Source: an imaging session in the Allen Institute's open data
# The mix of inhibition in visual cortex shifts during one-second bouts of a rhythm

About four times a minute, the inhibitory neurons in this mouse's primary visual cortex began to pulse together at about 3.7 Hz. Each bout lasted about a second. Bouts came when the mouse was at rest, and most readily a second after the stripes on the screen turned. At the height of a bout, one set of cells near the surface and a large deeper set doubled their signals, while a small deep set that was otherwise among the most responsive dropped out.

Beneath this shifting, the same population held a steady pattern that identified the motionless stripes for as long as they stayed on the screen. The mouse made no measurable use of it. It was at the first stage of learning a task, and it performed at chance. The session therefore shows what inhibition in visual cortex does before vision has come to guide the behaviour.

## The cells and the task

Cortical inhibition comes from several families of interneurons. Parvalbumin cells inhibit the bodies of excitatory neurons, and somatostatin cells inhibit their dendrites. VIP cells mostly inhibit other interneurons. Neurogliaform cells, common near the surface, release the inhibitory transmitter GABA diffusely. In this male mouse, 20 weeks old, a genetic label for inhibitory neurons in general drove the calcium indicator jGCaMP8s. The families were recorded together, but the label does not tell them apart.

Eight planes, from 27 to 304 µm deep, were imaged about 11 times a second for an hour. They span a patch 400 µm wide, from layer 1 to about the bottom of layer 2/3. They yielded 433 cell bodies with usable signals, after possible duplicates between planes were set aside. Activity is given as the percentage change in fluorescence (ΔF/F), and differences in it as points. Uncertainties and shaded bands are standard errors.

A stationary grating stayed on the screen throughout the task. It turned by 90° on 298 occasions, typically 9 seconds apart, and a prompt lick earned water. Licking too early postponed the turn, and 20 turns brought free water. The grating took four angles. In the published protocol a black–white edge lies at the centre of the screen (Groblewski et al., 2020). I therefore take 0° and 180° to be the same stripes with black and white exchanged, and likewise 90° and 270°.

The mouse licked in time after 51 of 278 test turns (18%), and after 8 of 41 sham turns in which nothing changed (20%). Its spontaneous licking alone predicted about the same rate. It walked for only 8% of the hour. Mostly it sat and fidgeted, nudging the wheel for about a second every 5 seconds or so, and licking during two thirds of these movements. Licks fell from 1,254 in the first third of the session to 264 in the last.

## 1. The interneurons pulse together, most readily just after the stripes turn

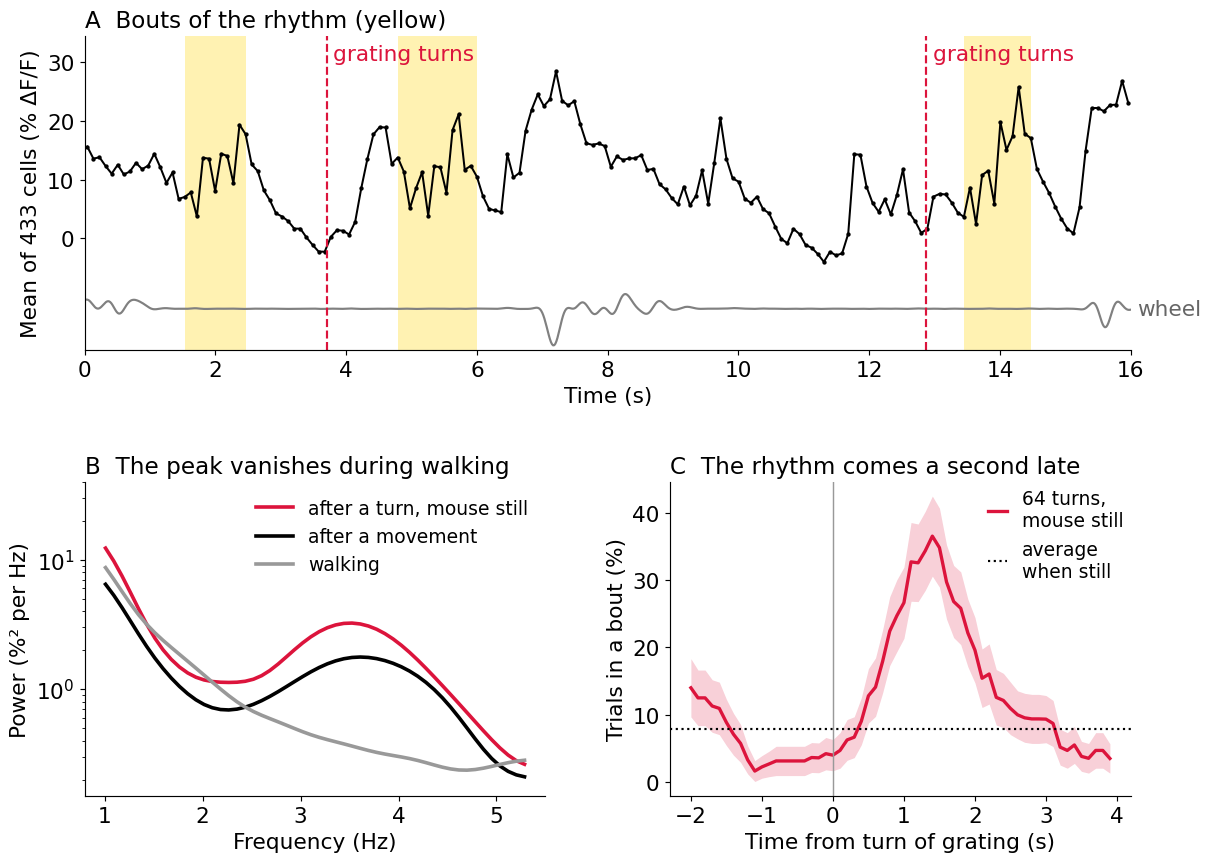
The population produced 241 clear bouts of the rhythm, with a median length of 0.9 seconds, or three to four beats. Bouts grade into weaker ripples, so looser and stricter definitions give from 508 down to 73. Clear bouts filled 7.8% of the time when the mouse was still and 0.15% of the time when it walked. They were about as common late in the hour as early.

Nearly the whole depth took part. Of the 433 cells, 408 followed the beat of cells in other planes, and 399 of those peaked within a sixth of a cycle of it.

A turn of the grating brought on the rhythm after a delay. On 64 turns the mouse neither moved the wheel nor licked, and a bout began within two seconds on 29 of them (45%). Equally still stretches without a turn gave 11%. The median delay was 1.0 second, long after the visual response had risen. Even so, only about a third of all bouts followed a turn.

The end of a movement did much less. About a second afterwards, the rhythm was up to about 50% stronger than at the end of the movement, but at most about 20% stronger than in prolonged stillness. A clear bout followed only about 15% of movements, little more than stillness alone would give.

A shaking brain is an unlikely cause. Each shake should brighten some cells and dim others, and shaking should grow with movement, whereas these cells pulsed in step and the rhythm vanished during walking. Nor is it a faster rhythm, such as licking, disguised by slow imaging: the planes were scanned at staggered times, and their delays fitted a true frequency near 3.7 Hz. The mesh of labelled fibres around the cells, the neuropil, pulsed too. But 393 of the locked cell bodies pulsed more strongly than their surroundings, typically by a third.

Other work has found visually evoked 3–5 Hz oscillations that make visual cortical neurons less responsive (Einstein et al., 2017), and has tied this rhythm to the loop between thalamus and cortex (Nestvogel and McCormick, 2022). The bouts here are probably the same phenomenon. My guess is that the loop rings as a burst of drive subsides, although the thalamus was not recorded.

## 2. During the rhythm two groups of cells rise and a third drops out

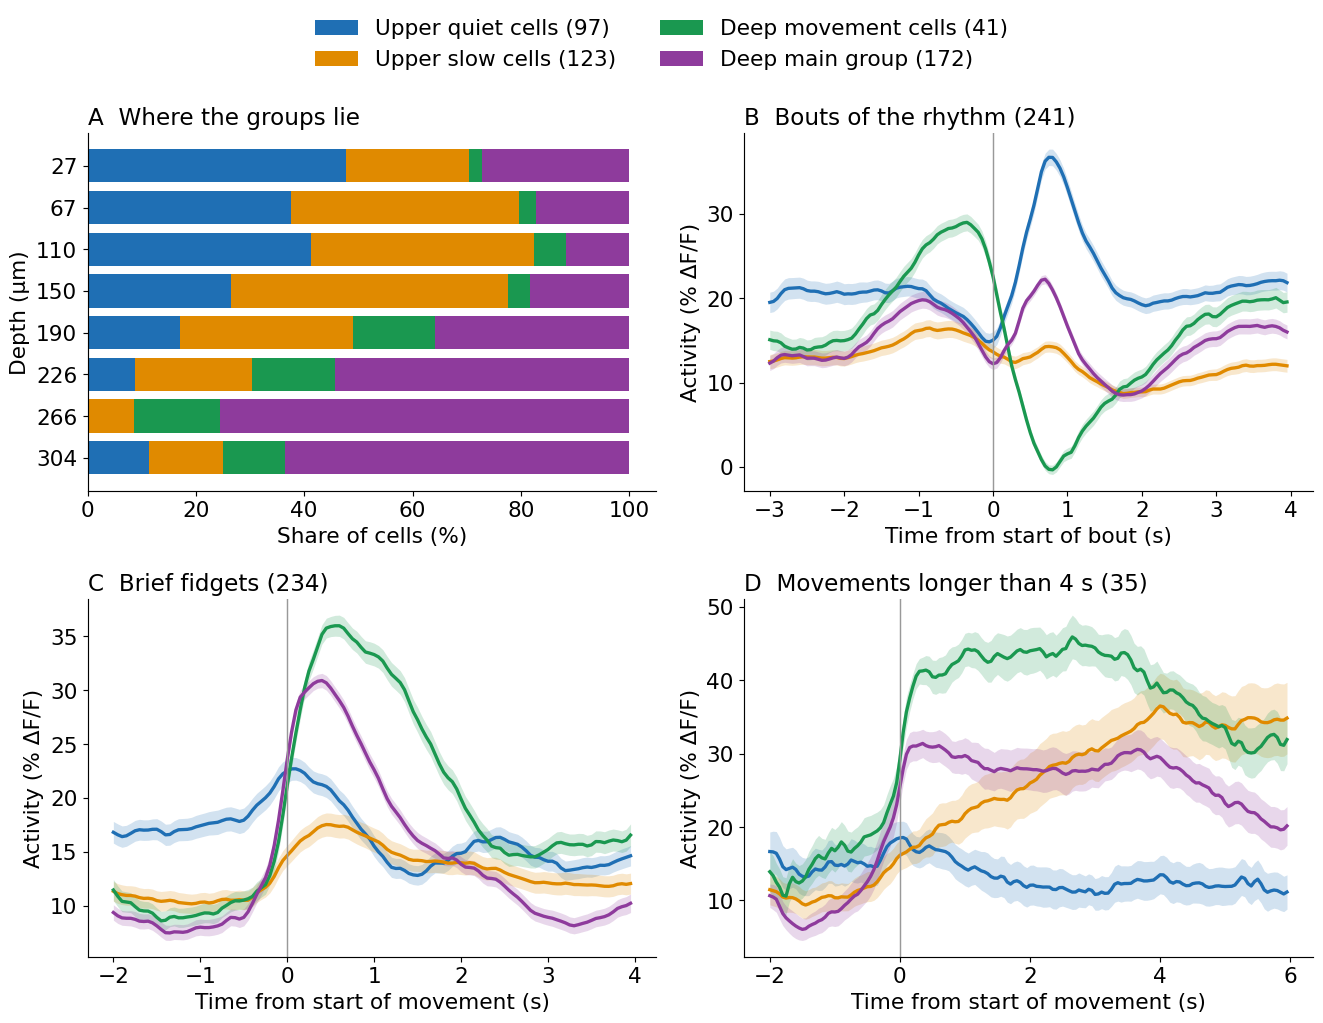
Sorted only by how their activity rose and fell together, the cells fell into four groups. The borders are soft, but the sorting is repeatable: 92% of cells landed in the same group when the two halves of the hour were sorted separately. Depth played no part in the sorting, yet the groups differed in depth while mingling side by side.

There were 97 "upper quiet" cells, named for their activity in quiet periods, at a median depth of 110 µm. There were 123 "upper slow" cells at 150 µm, 41 "deep movement" cells at 226 µm, and a "deep main" group of 172 cells at 266 µm.

From ordinary stillness to the height of a bout, the upper quiet cells went from 16% to 33% ΔF/F, and 96 of the 97 rose reliably. The deep main group went from 10% to 20%. The upper slow cells barely changed. The deep movement cells first surged, to about 29% just before the bout, and then fell to 2%, against 16% in ordinary stillness. Of the 41, 37 fell reliably. Averaged over whole bouts the changes were smaller, with the upper quiet cells at 27% and the deep movement cells at 7%.

This swap was more than the aftermath of a wheel movement. In 37 bouts far from any movement or turn, the upper quiet cells still gained 20 points and the deep movement cells lost 16, again after a surge, though a smaller one. The swap also appeared in each half of the hour when the groups were defined from the other half.

The size of the fall is less certain than its direction, because it depends on subtracting the neuropil's glow. Without that subtraction, the deep movement cells dimmed only slightly on average: 18 did so reliably, and some brightened. Their surroundings grew brighter at the same time, however, and no cell in the upper quiet or deep main groups dimmed.

Work that identified interneurons by their genes found that some parvalbumin and neurogliaform subtypes are most active when the cortex oscillates, while some somatostatin subtypes prefer running (Bugeon et al., 2022). My guess is that the upper quiet cells include neurogliaform cells, the deep main group is rich in parvalbumin cells, and the deep movement cells are somatostatin cells. The match is imperfect, since the deep main group was also strongly driven by movement. If the guess is right, a bout briefly replaces targeted inhibition of dendrites with diffuse inhibition near the surface and pulsed inhibition of cell bodies. The recording cannot say whether the dropped cells are inhibited or simply lose their excitation, or whether their fall is a cause or an effect of the rhythm.

## 3. A fidget drives the cells harder than the rewarded cue

Across 234 brief fidgets well away from any turn, 362 cells increased their activity. The population rose by 12.6 points in the first second, against 6.7 points for a turn seen while still. Licking was not required: fidgets without licks gave 10.3 points. Water added nothing evident in that second. Rewarded bouts of licking, which always came with a turn, gave 9.0 points and unrewarded ones 11.4.

On held-out stretches of the session, movement and licking accounted for 16% of the average cell's variance from one half second to the next. Which grating was present accounted for 7%, and the moment of turning for 1%. Most of the variance remained unexplained.

The groups joined a fidget in order. The upper quiet cells were halfway through their small rise 0.2 to 0.3 seconds before the wheel moved, a lead that came mainly from fidgets with licks. The deep main group reached halfway just before the movement, and the deep movement cells a tenth of a second later. The deep groups then dominated, gaining 20 and 24 points, against 3 for the upper quiet cells.

A rise that precedes the wheel suggests an internal signal of arousal or of preparing to move. But the wheel misses movements of the face and eyes. An eye movement would slide the stripes across the retina, so part of this response may be visual.

## 4. The upper slow cells build up during long movements

The upper slow cells responded weakly to brief events, gaining 2 points after a turn and 6 during a fidget. In 35 movements that lasted more than four seconds, however, they kept climbing after the deep groups had levelled off. They had gained 21 points by two to four seconds in. Their fluctuations persisted for about 10 seconds, as did those of the upper quiet cells, compared with 1 to 1.5 seconds in the deep groups.

They were also very active during the 20 seconds before the task and the 20 seconds after it, when the screen was presumably blank. They averaged 68% and 86% ΔF/F then, against about 15% during the task. Task periods with similar amounts of wheel movement averaged only 24% and 13%. Yet they reached such levels three times with the grating present, once averaging 111% over 20 seconds of heavy movement.

Other cells rose outside the task too. The deep main group roughly doubled in both periods, and the upper quiet cells tripled in the second. Only the deep movement cells showed no rise. They stayed near 10% even when the wheel moved, against 34% during movements in the task, so their response to movement may need the grating.

VIP cells are known to follow locomotion, to be suppressed by high-contrast gratings, and to exchange inhibition with somatostatin cells (Millman et al., 2020). Somatostatin cells respond more to large stimuli during locomotion (Dipoppa et al., 2018). My guess is that the grating restrains a VIP-like group, and that strong arousal can override it. The evidence for restraint is two short episodes at the edges of the recording, when arousal may also have been unusual.

## 5. Inhibition keeps reporting where the stripes lie

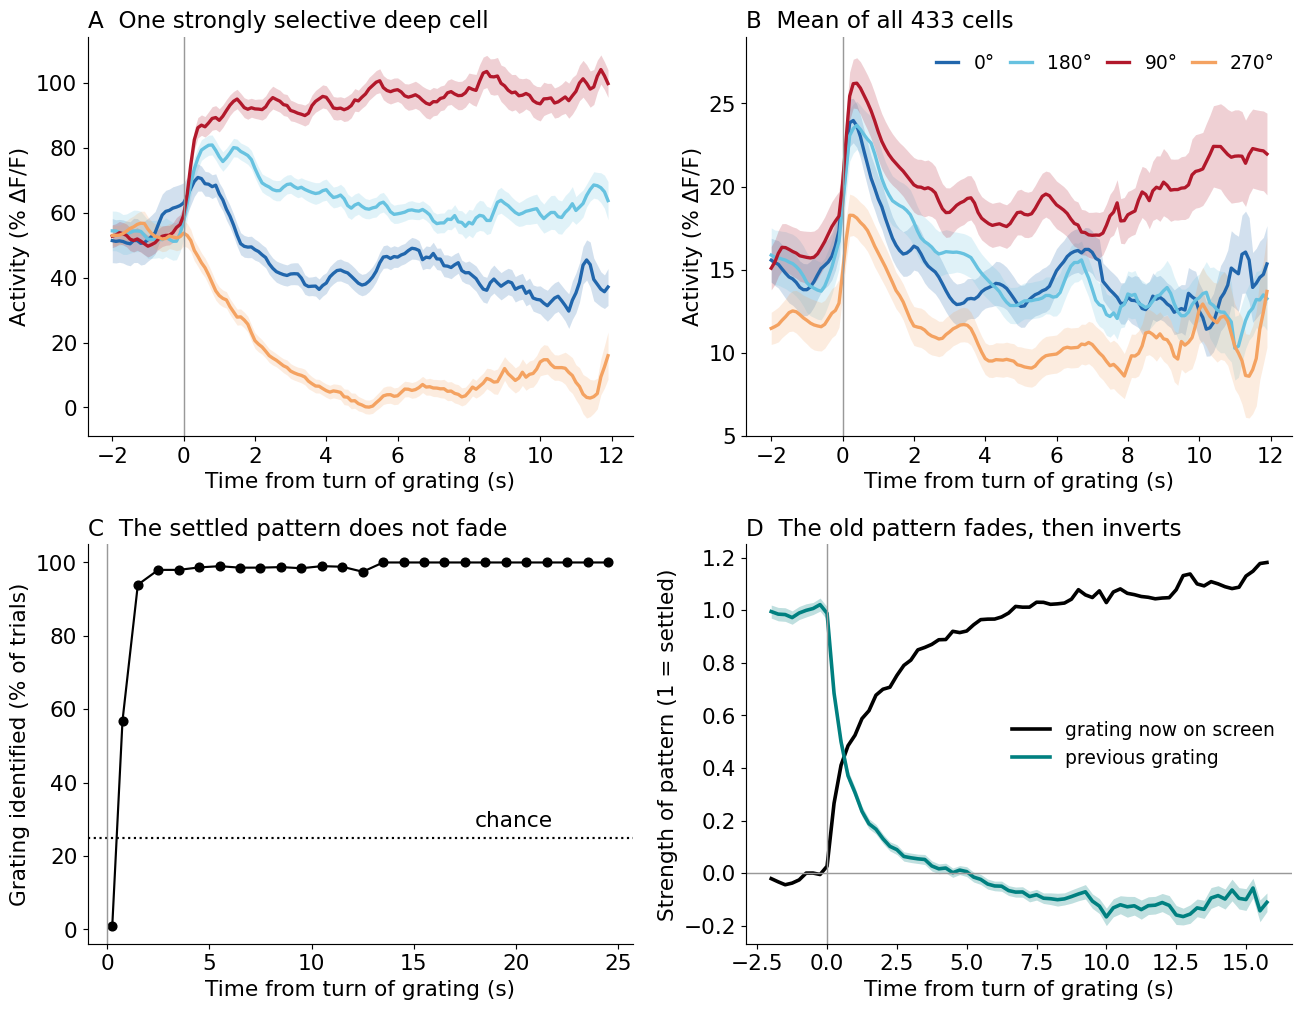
An unchanging image might be expected to fade from cortical activity. This one did not. Three to seven seconds after a turn, 349 cells (81%) were still at a level that depended on which grating was present, after allowing for movement, licking and slow drift. Shuffling the grating labels typically left none. The proportion was highest in the deep main group, at about 95%.

The population pattern identified the grating on 294 of 297 held-out presentations. It was still right on all 18 presentations that lasted 25 seconds. This readout of the settled pattern fell below chance in the first half second, while the old pattern lingered, but one learned from that half second was already 92% correct.

Among selective cells, the gap between the best and worst grating was 14 points at 3–7 seconds and 18 points at 12–20 seconds. A readout learned in the first third of the hour was 96% correct in the last third. The pattern even survived the rhythm: half-second samples were read correctly 97% of the time during bouts, against 99% in ordinary stillness. Calcium signals are slow, so a brief interruption could have been missed.

The surprise is what the cells distinguished. While 204 cells separated the two orientations, 265 separated 90° from 270°, and 146 separated 0° from 180°. Those pairs share an orientation and should differ only in where the dark and light bars fall.

For one pair, the preference was lopsided: 227 cells favoured 90° and only 38 favoured 270°. The population mean was 18% ΔF/F under one and 10% under the other. Some of that gap was present before the turns, apparently by chance, and allowing for it leaves 4 to 7 points. The preference also varied gradually across the patch (correlation with position 0.27, where shuffles rarely exceeded 0.11).

Stray light from the screen is a poor explanation, because cells in the same patch had opposite preferences and the bias was concentrated between 190 and 266 µm deep. More probably, this patch of cortex views so small a part of the screen that its cells share much the same bar or edge. Mouse visual cortex also contains domains that favour light or dark (Tring et al., 2022). Interneurons that pool their neighbours would inherit such a local bias. On this reading, steady inhibition traces the layout of the image across the cortex. Receptive fields were not mapped, so I cannot say whether the favoured bar was light or dark.

## 6. The previous grating leaves a faint negative trace

After a turn, the pattern that marked the previous grating's bar positions fell to half strength in 0.5 seconds and reached zero at four to five seconds. Much of this decay, like the slow rise of the new pattern, probably reflects calcium lingering in the cells.

The old pattern then inverted. At 7–9 seconds it stood at −11 ± 2% of its former strength, across 159 presentations. The population now leaned slightly towards the black–white reverse of what it had last seen. The inversion appeared for both orientations and without neuropil subtraction. The grating still to come, which the cells could not know, had no such effect. Firing estimated from the calcium signal reversed within the first half second, so the inversion may begin long before the fluorescence shows it.

Lingering calcium would keep the original sign, so this looks like adaptation, a neural counterpart of a negative afterimage. It could arise as early as the retina. It was not constant, however: it measured −17 ± 3% in the first half of the hour and an uncertain −4 ± 3% in the second.

## 7. The fast response to a turn outlasts the mouse's interest

On 156 turns free of movement, 316 cells rose within the first third of a second and 12 fell. The mean rise was 6.9 points, and sham turns gave none. Three groups reached half their peak within about 70 milliseconds of the turn. The deep movement cells followed some 30 milliseconds later, with the largest response. Such a lag would fit cells driven through local excitatory neurons, although indicator kinetics could also produce it.

The response did not wear out. It measured 6.3, 7.0 and 7.2 points in successive thirds of the hour, while the mouse licked less and its success rate fell from 34% to 7%. It did not depend reliably on how long the previous grating had been shown, or on whether the previous turn had brought water.

One result seems at first to link the cells to perception. In the first 200 milliseconds, turns followed by a successful lick gave 10.1 points and missed turns gave 6.7. But activity also ramped up before spontaneous licks, and that ramp alone was enough to supply the difference. Most successes were probably turns that happened to arrive as a fidget was starting.

## What this session adds

In this one mouse, on one day, the inhibitory cells carried two largely separable things. The relative levels of individual cells reported the image, steadily and almost without error. The balance between groups reported the animal's state. The deep main group rose both with movement and during the rhythm, but its partner changed within a second: the deep movement cells in the first case, the upper quiet cells in the second.

The mouse's failure at the task cannot be blamed on a missing visual signal in this patch of cortex. My guess is that learning must chiefly connect that signal to licking, and must do so against the larger signal that accompanies the mouse's own movements. The cell identities proposed here remain guesses until these same neurons are typed by their genes.

